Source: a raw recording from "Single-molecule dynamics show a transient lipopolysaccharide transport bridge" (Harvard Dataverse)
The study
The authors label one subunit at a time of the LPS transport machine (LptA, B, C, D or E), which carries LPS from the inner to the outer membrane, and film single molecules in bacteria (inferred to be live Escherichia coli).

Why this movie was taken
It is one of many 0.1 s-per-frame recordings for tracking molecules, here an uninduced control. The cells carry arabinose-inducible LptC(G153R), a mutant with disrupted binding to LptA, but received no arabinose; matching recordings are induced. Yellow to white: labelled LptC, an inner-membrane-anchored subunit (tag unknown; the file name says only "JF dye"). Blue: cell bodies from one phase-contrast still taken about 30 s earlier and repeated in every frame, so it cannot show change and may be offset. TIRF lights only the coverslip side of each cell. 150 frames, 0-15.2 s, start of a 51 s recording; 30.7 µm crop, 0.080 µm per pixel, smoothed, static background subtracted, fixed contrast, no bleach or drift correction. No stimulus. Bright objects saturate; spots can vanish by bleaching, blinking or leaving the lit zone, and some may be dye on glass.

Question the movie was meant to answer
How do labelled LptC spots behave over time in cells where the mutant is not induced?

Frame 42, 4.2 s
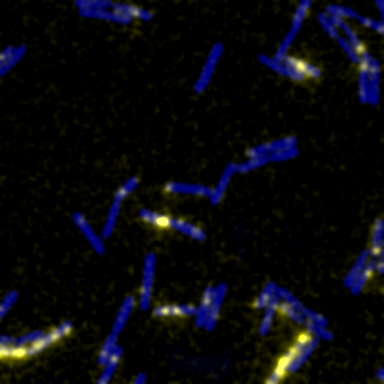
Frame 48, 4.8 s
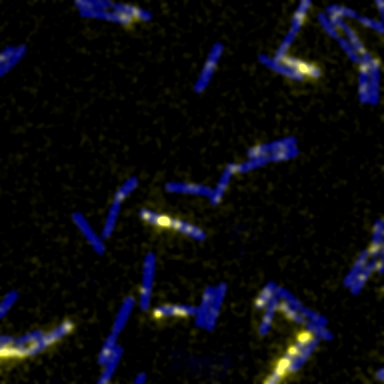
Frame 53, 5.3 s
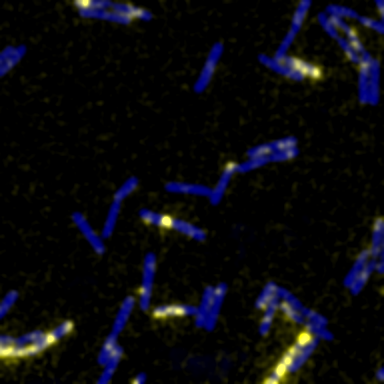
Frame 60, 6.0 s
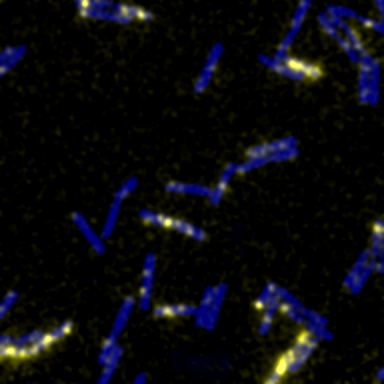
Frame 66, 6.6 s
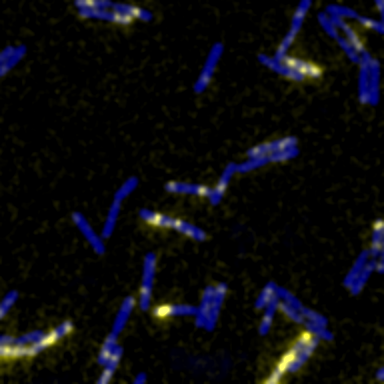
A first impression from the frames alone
Moving LptC stops at the spot where LptC had been held about 9 s earlier. Seen: a bright LptC group sits at one place from about 3.5 to 5.4 s (settling there by 5.2-5.3 s). After that place empties and the cell goes nearly dark, a spot appearing at 13.3-13.4 s moves toward mid-cell and stops by 14.2 s. By eye on the contact sheets, its resting place matches the 5.2-5.3 s position to roughly 0.1 µm. A spot was also close to it at 0.0 s. The notes describe the arrest but not that it landed on a used site. Established: outer-membrane partners barely diffuse. Inference: a long-lived docking place (LptA on LptD/E, or a patch of them) may outlast one LptC occupancy and capture another. Chance is not negligible, because the cell is only about 5 µm long and several sites were compared.

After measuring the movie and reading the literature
One LptC return to a used spot; likely chance
In one bacterium a bright LptC group did slow down within about 0.1 µm of where another had been 9 s earlier, but across six movies such arrivals at emptied places were no clearer than chance, and a faint spot sat about 0.2 µm away for most of the movie.

LptC is the inner-membrane piece of the bridge that carries lipopolysaccharide outward. Because outer-membrane partners stay put, a place that has held LptC might catch another later. The claim needs three tests: that the place emptied, that returns exceed chance, and that the place holds LptD. The second came out without support, the third cannot be run here, and the first is mixed.

This is one event in one cell. A bright object starts about 1.2-1.4 µm along the 5.2 µm cell, moves toward mid-cell and slows at 1.99 µm in frames 140-146. A group had been at 1.95 µm in frames 52-53, with drift below 0.02 µm. That group wandered between 1.69 and 2.06 µm, so the match is to its last moments.

Did the place empty? The exact point had no fitted source in 61 of 69 frames between the events, so in that sense yes, which favours the reader. But a faint spot about 0.2 µm away was fitted in 64 of those 69 frames, so the neighbourhood was not dark. During frames 140-146 it was not separately fitted in any of 7 frames, so whether it persists beneath the bright spot is not shown.

Is it more than chance? In this cell a random rest position, weighted by brightness, lies within 0.10 µm of some earlier stationary segment with probability 0.42; for the specific earlier position the value is 0.076, or 0.028 at 0.04 µm. Across six movies, arrivals by moving spots at emptied places number 7 against about 3.5 expected, and no single movie is significant (P 0.055 to 1.0). The test found most injected returns (16 of 20, 16 of 20 and 17 of 20). Without the moving-in requirement three of six movies show an excess of emptied coincidences, two of them induced; blinking of fixed spots could do this, but that is untested.

Could processing produce it? The blue outline is a single still and plays no part in the positions. Saturation and smoothing blur overlapping spots, so bright centroids near the faint spot may be pulled toward it. Fixed contrast makes the faint spot easy to miss by eye. The excerpt covers 15 of 51 s, so later returns are unseen.

The best reading, as inference, is a chance near-match in a busy stretch of a short cell. The nearest work opened, PMC11912417, reports immobile outer-membrane proteins and LptD islands, which keeps docking possible at about one in ten. The source paper could not be opened. Nothing new is established.

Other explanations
1) Re-capture at an emptied LptA-LptD/E dock: not excluded for this one event, since the exact point was empty of a fitted source in 61/69 gap frames; no significant excess elsewhere. About 10%.
2) The faint spot marks an occupied dock or a stuck dye, and the bright group was slowed by neighbouring docks: not excluded; the offset is 0.2 µm. About 7%. The faint spot's identity (bound LptC or dye) cannot be decided here; never-empty sites outside outlines were 0 in main but 6, 2 and 2 in three other movies.
3) Drift: excluded at 0.016 µm.
4) Blinking of one fixed molecule: excluded for the travelling spot, seen moving over about 0.6 µm; it can produce emptied coincidences elsewhere. Remaining few percent: saturation and unresolved overlap shifting the centroids.

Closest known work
Nearest opened: PMC11912417 (passages): outer-membrane proteins and LPS immobile, LptD in randomly distributed islands; same idea of long-lived outer-membrane sites, but it does not track LptC or test re-use. PMC12498426 (passages): says bridge jelly-roll interactions are transient and cites the source paper; NMR, no tracking. PMC10842706 (source, could not be opened): live LptC dynamics by title and record. PMC8727689 (abstract only): LPS-dependent Lpt complex stability; no live tracking. PMC5078992 (abstract only): single-molecule tracking of cell-wall synthases. Left as new: nothing established; only the untested idea of re-use.

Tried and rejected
First kymograph line missed the cell, redrawn. My first version said the place never emptied and that this met the refuting condition; a check contradicts that for the exact resting point, so it is withdrawn. Raw coincidences exceed the null in all 6 movies (67 vs 7.5, 35 vs 11.6, 18 vs 4.9, 22 vs 4.0, 42 vs 2.0, 84 vs 3.9), largely from continuous fixed spots cut into segments.
Against my reading: emptied coincidences, without the moving-in requirement, exceed the null in 3 of 6 movies: other5 9 vs 3.8 (P 0.01), other8 8 vs 3.8 (P 0.045), other4 9 vs 3.2 (P 0 of 200 draws); not in main 12 vs 6.7 (P 0.065), other3 9 vs 6.0 (P 0.195), other2 2 vs 1.8 (P 0.565). Blinking of fixed spots would give this, but I did not prove it does.
Controls: 20 injected moved-in returns raised the count 1 to 17 (main), 1 to 17 (other3), 3 to 20 (other5). Earlier injections without movement gave 14/15 emptied in main, 8/15 in other3. Injected spots have amplitude 120 and dim sites, so real sensitivity in crowded cells is lower. Very bright cell regions were excluded from this test, and outlined components can hold more than one cell. Could not run: fixed cells, LptD co-imaging, frames after 15.2 s.

